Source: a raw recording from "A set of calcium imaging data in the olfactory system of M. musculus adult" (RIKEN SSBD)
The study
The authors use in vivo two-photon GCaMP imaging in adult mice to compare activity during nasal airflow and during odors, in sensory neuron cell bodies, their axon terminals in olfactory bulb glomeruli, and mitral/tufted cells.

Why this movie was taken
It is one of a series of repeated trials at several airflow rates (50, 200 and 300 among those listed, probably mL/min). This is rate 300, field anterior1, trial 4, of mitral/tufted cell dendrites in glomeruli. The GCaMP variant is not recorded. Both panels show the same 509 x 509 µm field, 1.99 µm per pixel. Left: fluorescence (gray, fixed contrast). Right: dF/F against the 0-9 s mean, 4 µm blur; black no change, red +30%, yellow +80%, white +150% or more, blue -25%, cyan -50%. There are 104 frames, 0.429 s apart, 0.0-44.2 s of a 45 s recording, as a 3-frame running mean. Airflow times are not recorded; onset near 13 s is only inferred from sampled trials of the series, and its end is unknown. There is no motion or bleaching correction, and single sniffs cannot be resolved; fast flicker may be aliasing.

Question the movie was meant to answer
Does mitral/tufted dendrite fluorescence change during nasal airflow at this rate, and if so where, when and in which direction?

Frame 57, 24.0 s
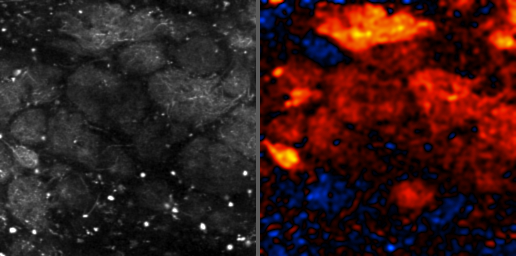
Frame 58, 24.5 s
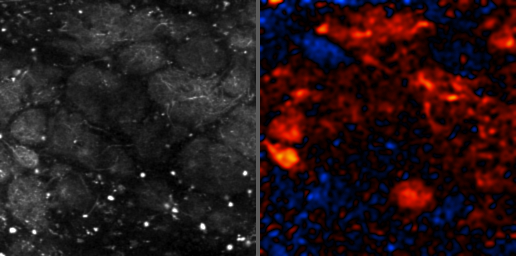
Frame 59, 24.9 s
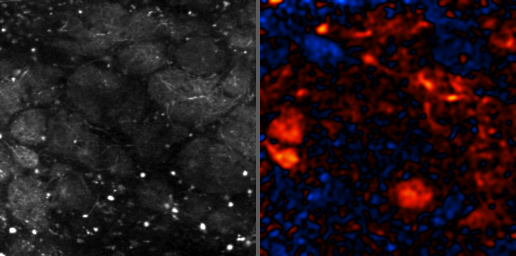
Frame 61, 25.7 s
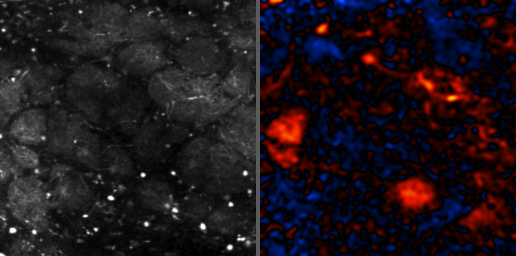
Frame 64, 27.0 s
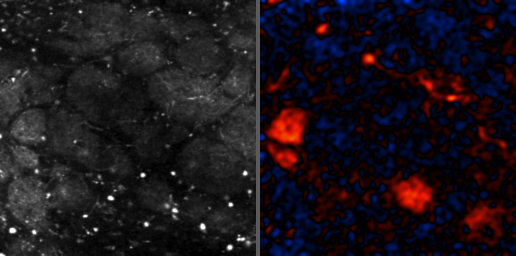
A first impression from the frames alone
A putative single cell stays active for seconds after its glomerulus falls quiet. Frames: as the diffuse tuft signal clears at 24.5-25.7 s, a spot, a thin process from it and a branched pattern inside one glomerulus stand out together. The spot brightens from about +15% to +37% by 24.9 s and reaches +40-45% at 27.0 s. Process and branches fade first, and the spot later. The arrangement resembles a soma, an apical dendrite and a tuft. Established knowledge: sister mitral and tufted cells share sensory input and are electrically coupled, so their tufts usually act together. Inference: one cell is still firing, or begins an off response, while its sisters are silent, so glomerular averages would hide it. Slower clearance from a soma than from a thin dendrite would explain the order of fading.

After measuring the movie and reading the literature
A cell that lights up when airflow stops
In one field of one mouse's olfactory bulb, a single cell-sized spot brightened for several seconds just after the surrounding airflow response collapsed, in all five trials examined at the two higher airflow rates (weakly in one) and not in the one low-rate trial.

A glomerulus pools many dendrites, so its average can hide a dissenting cell. The first reader saw a spot, a thin process and bright branches glowing as the airflow signal cleared, and proposed one cell that stays active.

What would settle this cannot be run here: a z-stack for continuity and cell type, and recorded airflow and breathing for cause and timing. With one plane, two cells can look joined.

The spot is real and does more than linger. It is soma-sized (8-13 um). From 24.0 to 27.0 s it climbs from +30% to +97% while its surround falls from 23% to 1% and the rest of the glomerulus reaches baseline. It rises in 5 of 5 trials at rates 200-300, weakly in one, and in 0 of 1 at rate 50. Ring size and display power do not change this; drift and focus do not explain it. In the rate-50 trial another glomerulus brightens at the same time, so an offset probably occurred. Rate dependence rests on that single trial.

The process covaries with the spot in three rate-300 trials (r 0.73-0.83; the mean is beaten by 0 of 70 control paths) and moderately at 200, but not in the weak trial, and poorly near the soma in two trials. One cell is likely, not shown.

The bright branches probably are not part of that response. They stay at +74-79% in trial 2, where spot excess is about a fifth of trial 1 and process excess is nil, and linger at rate 50 without the spot. Against this, spot and branch residuals correlate within four trials (0.74-0.89), which shared decay might explain. Branches also do not fade before the soma, as claimed.

The best reading is therefore an OFF response, which the reader offered as an alternative, rather than persistence. During flow no separate spot signal is detected, but activity proportional to the surround cannot be excluded. Release from inhibition, tufted identity and flow end near 24 s are inferences. Breathing resuming after flow is the main rival.

The nearest paper opened reports OFF responses to odor in about 3% of responding juxtaglomerular neurons. Another saw occasional mitral off responses but none in almost 1000 external-tufted/odor pairs. Sister-cell diversity is known. What is left as new is one neuron, in one field, with an airflow OFF rise and a probable link to an airflow-excited glomerulus. The probable source paper was not found and another airflow paper could not be opened, so novelty is provisional.

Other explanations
1. Spot, process and bright branches are one persistently active cell (about 15%). For: within-trial correlation of spot and branch residuals is 0.89, 0.74, 0.82, 0.83 (300_4, 300_3, 300_1, 200_4) and branch excess steps up near 24 s. Against: branches stay full in 300_2, linger in 50_3 without the spot, exceed the rest of the glomerulus during flow, and show mean t of -2.4 to 1.1 for the spot once shared branch and glomerulus signals are removed, though that test removes branch signal by design. Shared decay may explain the correlation. Branches of the same cell behaving separately are not excluded.
2. Unmasking of slow decay: rejected for the spot (raw rise); possible for the branches.
3. Breathing or sniffing resuming after flow rather than offset itself (about 25%): not testable, breathing not recorded; PMC3610170 warns of this at odor offset in awake mice.
4. Motion or focus: under 5%. Drift at most 0.25 px; baseline patch match 0.949 and 0.961 in the weak and strong trials.
5. Separate soma and coincidentally aligned process: about 15%; covariation opposes it, weak near-soma stretch allows it.
6. Juxtaglomerular interneuron or other GCaMP-positive cell: possible; line not recorded.

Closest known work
Nearest: PMC3578271 (opened, passages): juxtaglomerular neurons with OFF responses to odor, latency following stimulus duration; 3% of responding cells, 2% of glomerular regions. Same: soma-level OFF rise in the glomerular layer. Differs: odor rather than airflow, and in passages read no process traced into an excited glomerulus. That is all that is left as new, from one cell.
PMC4219419 (opened, passages): mitral cells occasionally show off responses, glomerular interneurons rarely, none in almost 1000 external-tufted-cell/odor pairs. Differs: odor; weighs against an external tufted identity here, or makes it an exception.
PMC6597857 (opened, passages): sister tufted cells differ in inhalation-linked dynamics; some respond to or are suppressed by clean air. Differs: no flow-offset rise in passages read.
PMC5890244 (opened, passages): sister mitral/tufted cells respond diversely to one odor. Differs: spikes, first sniff.
PMC12506969 (opened, passages): airflow detection in the bulb; no offset single-cell result in passages read.
PMC3610170 (opened, passages): sniff bursts at odor offset.
PMC6596515 (airflow patterns in the bulb): could not be opened.

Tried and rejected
Unmasking alone for the spot. Motion, duplicate frames, focus. Ring size and display power: no effect on which trials show the rise. Processing: the 3-frame mean blurs onset by about a frame but cannot make a rise lasting seconds; the dF/F blur and baseline were bypassed by using the gray panel; a single plane can make separate cells look joined, and this remains open.
Random discs: rank 1-3 of 249 at most beaten in four trials, 10 of 249 in 300_2, 177 of 249 in 50_3; the null includes true OFF structures. Rotated paths. Split halves for tuft spots: modest, selection not independent. Reciprocity with the glomerulus at (235,82), r=-0.95, n=4, noticed after the fact, not claimed. Across the four 300 trials spot-process r is 0.77 and spot-branch 0.28 (n=4), too few to decide. A check returned nothing and was rerun as; one search was refused at the limit.

